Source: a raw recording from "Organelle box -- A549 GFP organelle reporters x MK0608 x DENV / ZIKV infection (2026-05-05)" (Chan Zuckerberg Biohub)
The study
Live human lung adenocarcinoma cells (A549), each well with one GFP organelle marker and one mCherry virus reporter, are imaged with or without dengue or Zika virus, and with MK-0608 (an inhibitor of viral genome replication) or its solvent DMSO.

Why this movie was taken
It is one field of well G4, Zika virus plus DMSO, in a collection comparing organelles across infection and drug conditions; uninfected DMSO and MK-0608 wells were filmed with the same marker. Top left: GFP-G3BP1, a stress granule marker (maximum projection, which may not span the whole cell depth). Top right: label-free phase, one plane. Bottom left: mCherry pAL17, a ZIKV translocation sensor; from general knowledge, such sensors are anchored in the endoplasmic reticulum and are designed to enter the nucleus once cut by the viral protease. Bottom right: merge, GFP green, mCherry magenta. Four frames at 0, 6, 12 and 18 h after the first; filming began a few hours after virus was added, exact time and dose not given. 0.353 µm per pixel. Display gamma 0.7, fixed contrast; bright parts can saturate. No bleaching, drift or focus correction. Cells can move, divide or detach unseen between frames.

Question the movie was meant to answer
Do the distributions of G3BP1 and of the Zika sensor, and the appearance of the cells, change over 18 h in the Zika-infected well, and if so when and in which cells?

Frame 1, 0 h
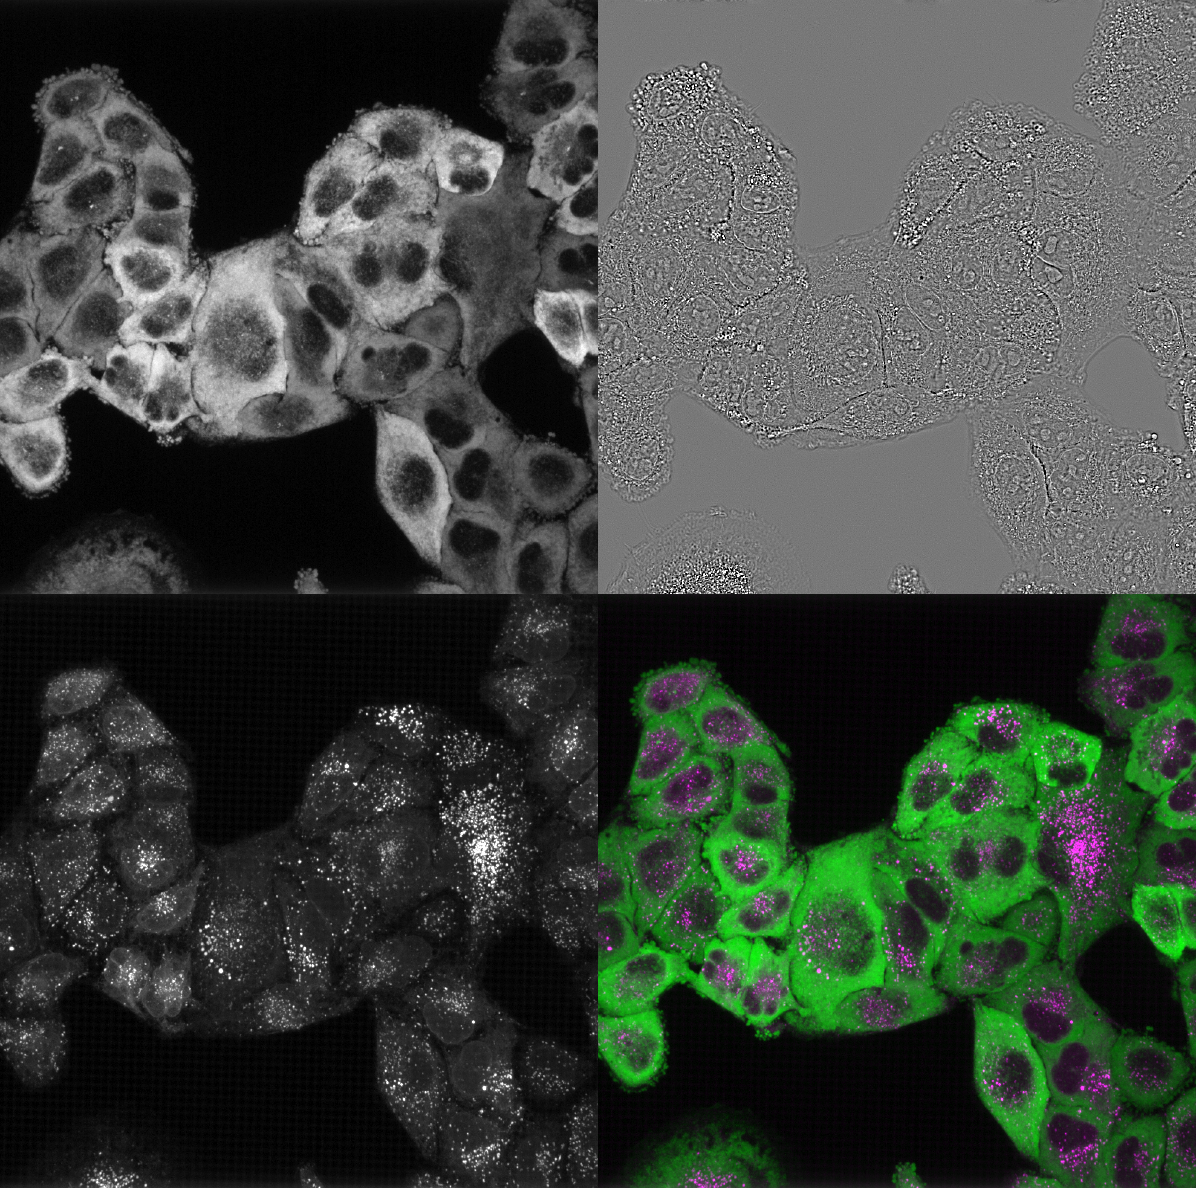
These A549 epithelial cells grow as attached islands, and each carries two reporters that probe different sides of infection. G3BP1 is an RNA-binding protein that normally stays dispersed in the cytoplasm. When stress kinases such as PKR, which senses double-stranded RNA, stall translation, it condenses with untranslated mRNA into stress granules. In other cells Zika often suppresses these granules and uses G3BP1 for its own gene expression [PMC6613768]. Zika replicates on ER membranes, where its NS2B-NS3 protease should cut the sensor and free mCherry to enter the nucleus. With only DMSO present, replication is not blocked by drug.

At this point the cells show little sign of a response. G3BP1 fills the cytoplasm smoothly and is largely kept out of the nuclei; the few tiny specks in some cells are too sparse to call a stress granule response, and uninfected cells have them too. Its level differs severalfold between neighbours, probably reflecting reporter expression. The sensor forms many puncta, often near nuclei, over a faint cytoplasmic network that rims several nuclei, as expected of uncut sensor in the ER and nuclear envelope; the puncta may be lysosomal or aggregated mCherry. Diffuse signal over the nuclei averages only about 1.2 times that of nearby cytoplasm, no more than in uninfected wells, so cleavage is not yet detectable in most cells. Phase shows spread cells with nucleoli and intact borders, so any infection here has not yet caused obvious damage.

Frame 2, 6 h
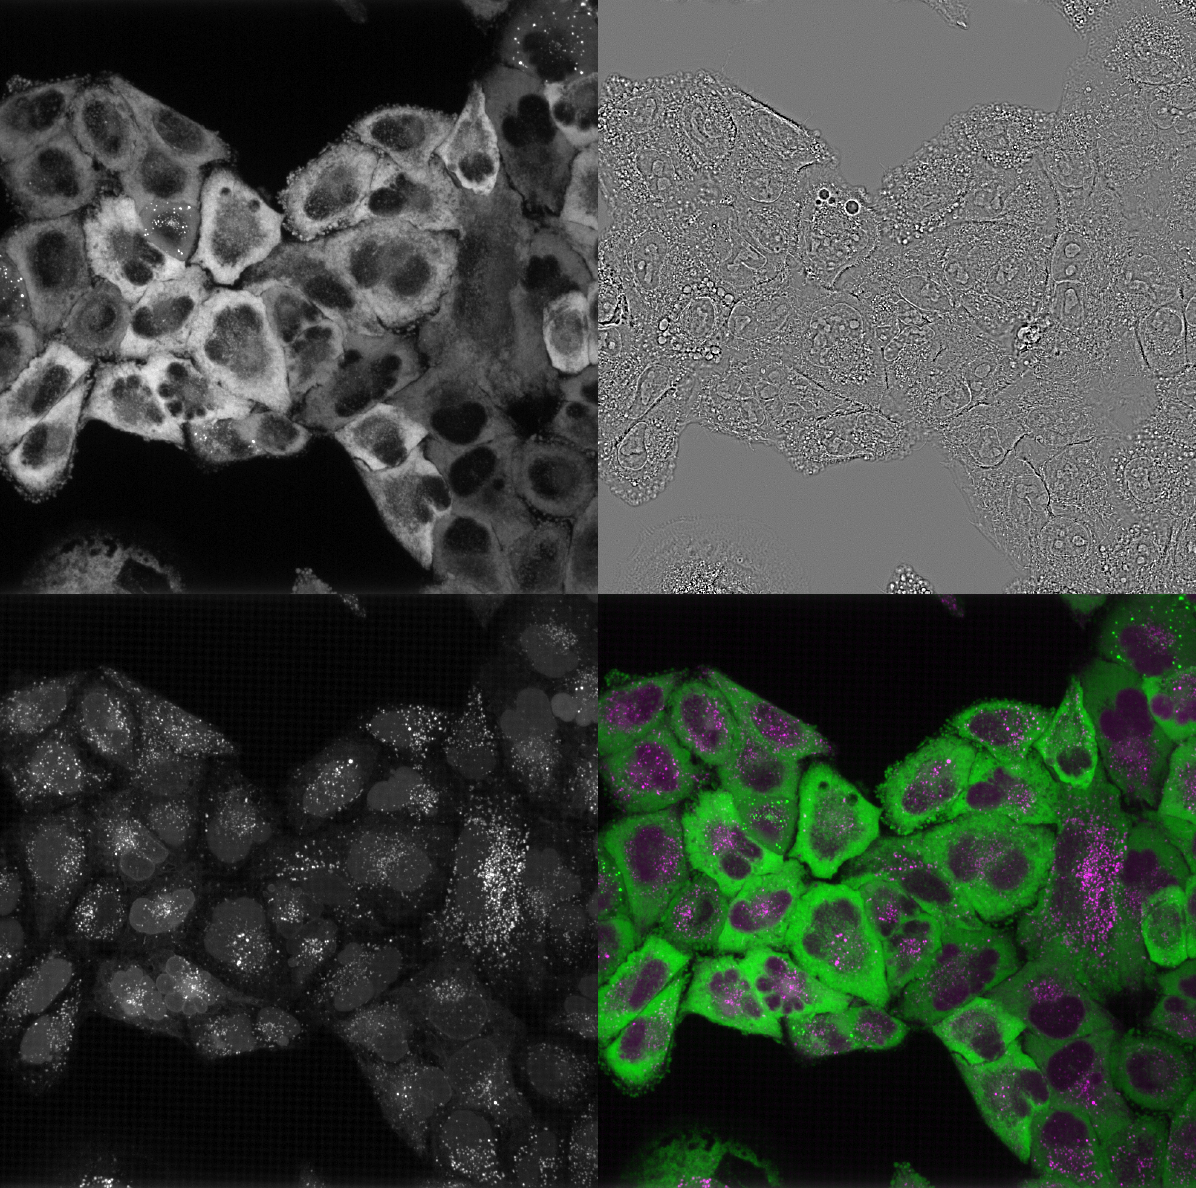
Infection now seems to be active in much of the island: the sensor evenly fills about half of the nuclei, at more than twice the level of nearby cytoplasm, whereas about one in ten did so at the start. The filled shapes match the G3BP1-poor nuclei, even their lobes, so overlying cytoplasm no longer explains the signal. Uninfected wells show only about one nucleus in twenty like this, so viral protease has probably built up enough on the ER to release mCherry. Other cells still carry sensor in a network and nuclear rim, as if uncut. The sensor puncta are as numerous as before and also occur without virus, so they are a poor readout of cleavage.

A few scattered cells have condensed G3BP1 into bright cytoplasmic granules, consistent with stress granules. The clearest of these cells also have sensor-filled nuclei, while most cells with filled nuclei keep G3BP1 diffuse. Perhaps double-stranded RNA sensing crosses its threshold in only a few cells, granules come and go between frames, or the virus suppresses them.

Many nuclei are indented or lobed, but lobed nuclei were present at 0 h and are as common in uninfected wells, so this looks like a trait of these cells rather than an effect of virus. Phase shows large vacuoles in a couple of cells, two matching G3BP1-free holes, but most cells remain spread and attached.

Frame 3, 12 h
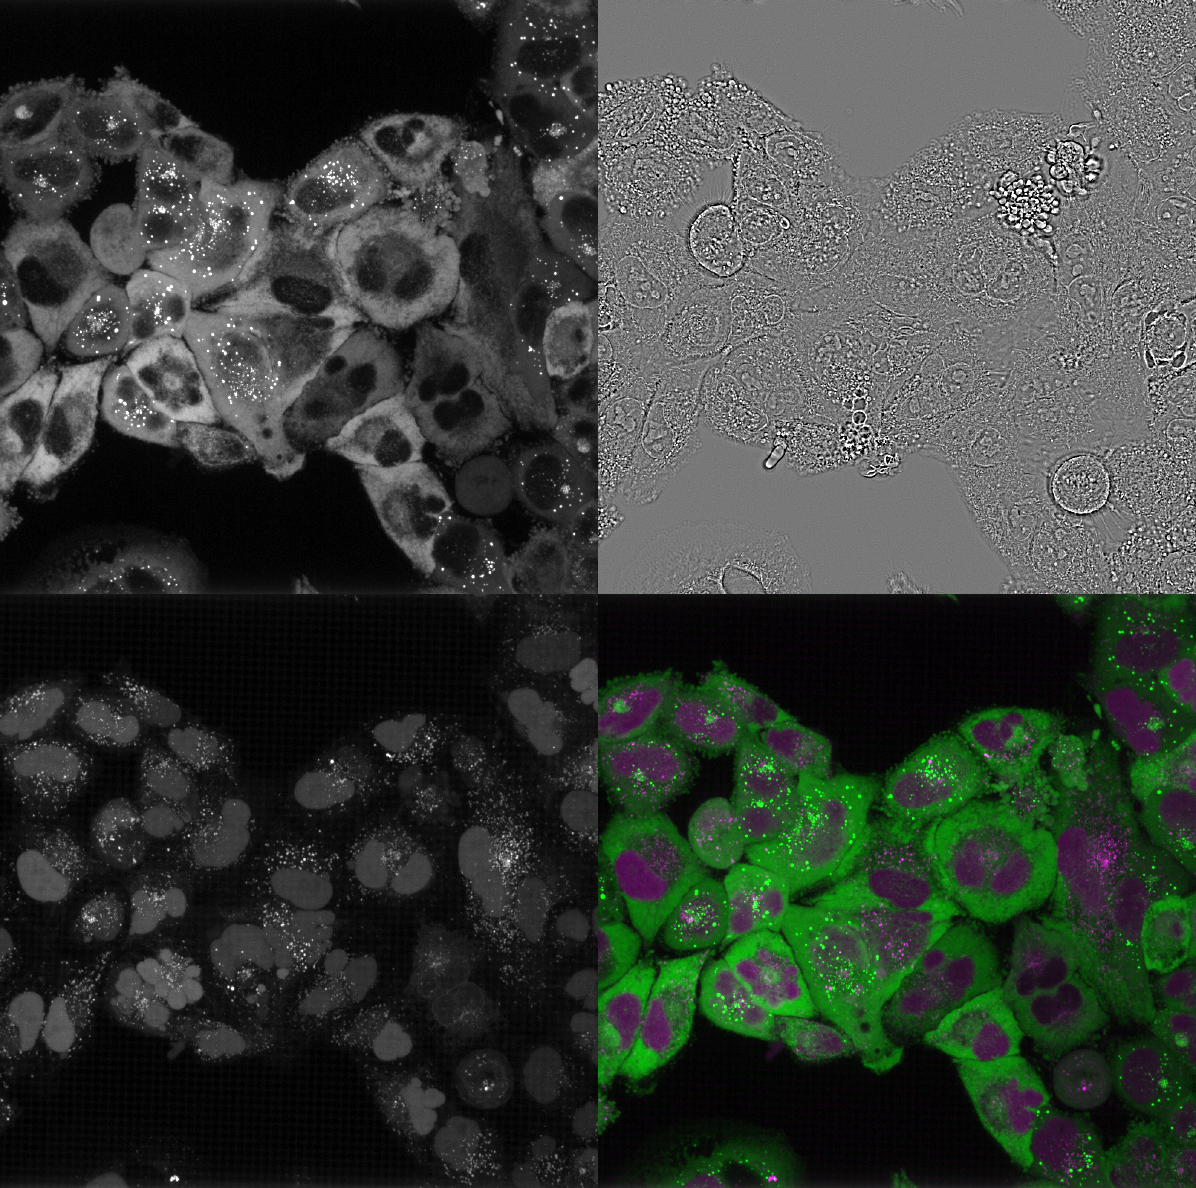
Infection has advanced across the island, and the G3BP1 response has spread with it. Most measurable nuclei, nearly nine in ten, now hold more than twice the sensor of their cytoplasm, while the cytoplasmic signal has halved since 6 h, as expected if viral protease keeps freeing mCherry from the ER. Two lobed nuclei in the lower right remain dim inside a faint sensor rim, so cells are not in step.

G3BP1 has condensed in many more cells, into numerous granules about seven times as frequent as at 6 h, often crowded beside the nucleus. In the upper left arm and at the right edge, a cell holds a compact clump there. Double-stranded RNA sensing probably drives this, but by which route is open: PKR makes stress granules, whereas RNase L in A549 cells makes smaller, round G3BP1 bodies without PKR [PMC7008361], and Zika can activate PKR in A549 without arresting translation [PMC10653888]. Granules appear in cells with filled nuclei and not in those with rims, yet several filled cells stay diffuse, so cleavage may be needed but does not predict granules; virus suppression or granule cycling could explain this.

Two cells by the upper notch have broken into blebs, probably apoptosis; one cell there had a sensor-filled nucleus at 6 h. Two others have rounded up with G3BP1 no longer excluded from a nucleus. In the lower-right one the sensor skirts a central zone, which suggests mitosis, though dying cells also round.

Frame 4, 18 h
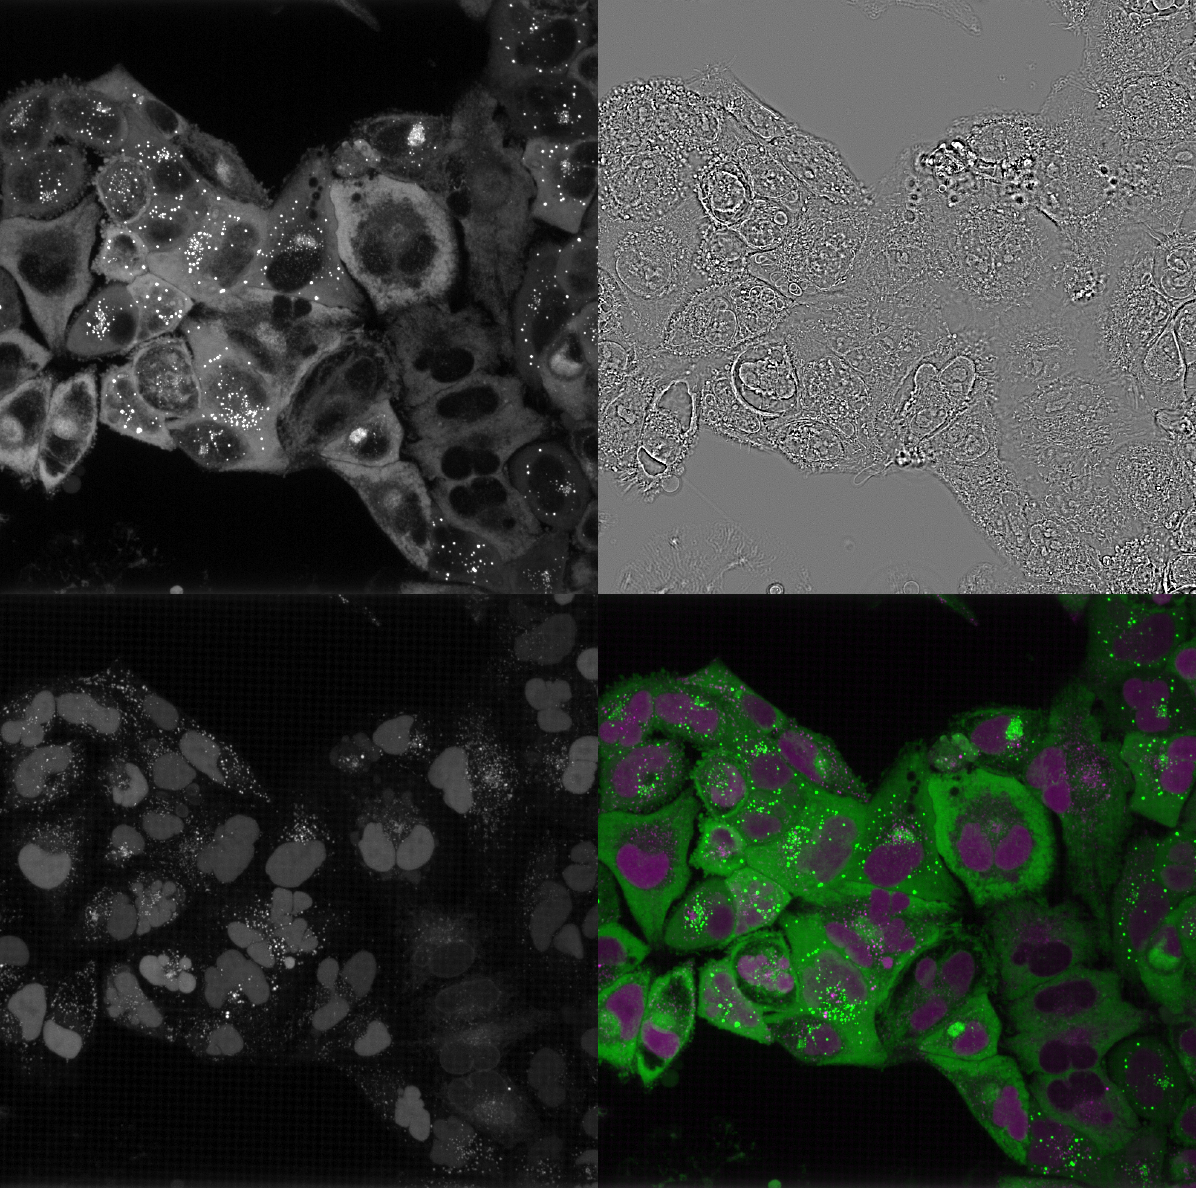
Infection is still heavy, but sensor release seems near its ceiling: most nuclei hold about as much freed mCherry as at 12 h, or slightly more, while injury mounts. The clearest exception is a lower-right group with dim nuclei rimmed by sensor over a faint network, the pattern of uninfected cells. These cells lack G3BP1 granules, so they are probably uninfected or at an early stage. The rounded cell there has been replaced by flat cells, two cells and one round one having become four nuclei, which supports mitosis, though division itself was not caught.

Granules persist in many cells. Two cells with diffuse G3BP1 and a perinuclear haze at 12 h, one by the upper notch and one near the lower edge, now hold dense clumps beside the nucleus. These may be late granules, protein aggregates, or G3BP1 at replication membranes, which Zika gathers into an aggresome-like mass beside the nucleus in A549 cells [PMC13288479]. The large cell with two nuclei still forms no granules although its nuclear sensor keeps rising. Average G3BP1 signal across cells has fallen about 39% since 0 h, against 14 to 23% in uninfected wells, so some of the loss may reflect infection.

Several cells now have large phase-sharp vacuoles, sharp outlines wrapped around the nuclei, or shrunken rounded bodies, which fits Zika-induced vacuolation. The separate cell below the island, which held granules at 12 h, has left only faint footprints, so it probably detached. The island has stopped spreading.

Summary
Zika builds replication sites on the ER of these A549 cells. Its protease there should cut the sensor, letting mCherry enter nuclei, while viral double-stranded RNA can drive G3BP1 into granules. At 0 h G3BP1 was almost entirely diffuse, and the sensor lay in puncta and a faint ER network with nuclear rims, as in uninfected cells. By 6 h sensor filled about half of the nuclei, but only scattered cells had G3BP1 granules. By 12 h nearly nine in ten measurable nuclei were filled, the cytoplasmic sensor had halved, and granules were common. Two cells had blebbed, probably dying, and two had rounded up. By 18 h nuclear sensor had roughly levelled off, granules persisted, and some cells held dense G3BP1 clumps beside the nucleus. Large vacuoles or shrunken outlines marked injured cells, and the isolated cell below the island was gone. A lower-right group kept rimmed, dim nuclei and diffuse G3BP1, so infection probably had not reached all cells, or reached them late; one cell there probably divided.

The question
Yes, all three change, but not in every cell. Nuclei holding more than twice the sensor of their cytoplasm rise from about 10% at 0 h to 47% at 6 h and 89% at 12 and 18 h. G3BP1 granules appear in a few cells at 6 h and many at 12 and 18 h, though several sensor-positive cells stay diffuse. Overt damage is limited at 6 h and clearer at 12 and 18 h. A second field of the same well shows the same sensor and granule changes. In three uninfected DMSO fields and one uninfected MK-0608 field, few nuclei fill (under 20% at any time) and granules stay rare, apart from one cell with a transient burst at 12 h. Those fields also keep filling with cells, while this island stops spreading after 6 h. Imaging and culture time alone therefore do not explain the changes, and infection probably does, but each condition is one well. Dependence on viral replication is untested here, because an infected MK-0608 well was not compared.

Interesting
1. Sensor cleavage and granules separate in one direction. The large cell with two nuclei has strong nuclear sensor at 12 and 18 h but shows no granules in any frame, whereas cells with uncut, rimmed sensor have none. Cleavage may come first, with the virus then blocking assembly or granules cycling unseen. The mismatch is clear, its cause unknown. Imaging every few minutes, then staining for double-stranded RNA and phosphorylated eIF2α, could separate these.

2. The granules may not all be classical stress granules. RNase L in A549 cells makes small round G3BP1 bodies that form without PKR and resist emetine [PMC7008361], and compact clumps beside nuclei appear in two cells at 12 h and others by 18 h. The clumps could be merged granules, aggregates, or G3BP1 at the aggresome-like replication clusters known from A549 cells [PMC13288479]. Confidence in their identity is low. PKR and RNase L knockouts, cycloheximide or emetine, and poly(A) RNA, NS3 and vimentin staining would test this.

3. Lobed nuclei, including a rosette already visible at 0 h, are a poor sign of infection. They look dramatic once filled with sensor, but are similarly common in uninfected wells. Confidence is moderate, since nuclei were outlined from G3BP1 exclusion; a nuclear stain followed in single cells would show whether infection adds any bending.

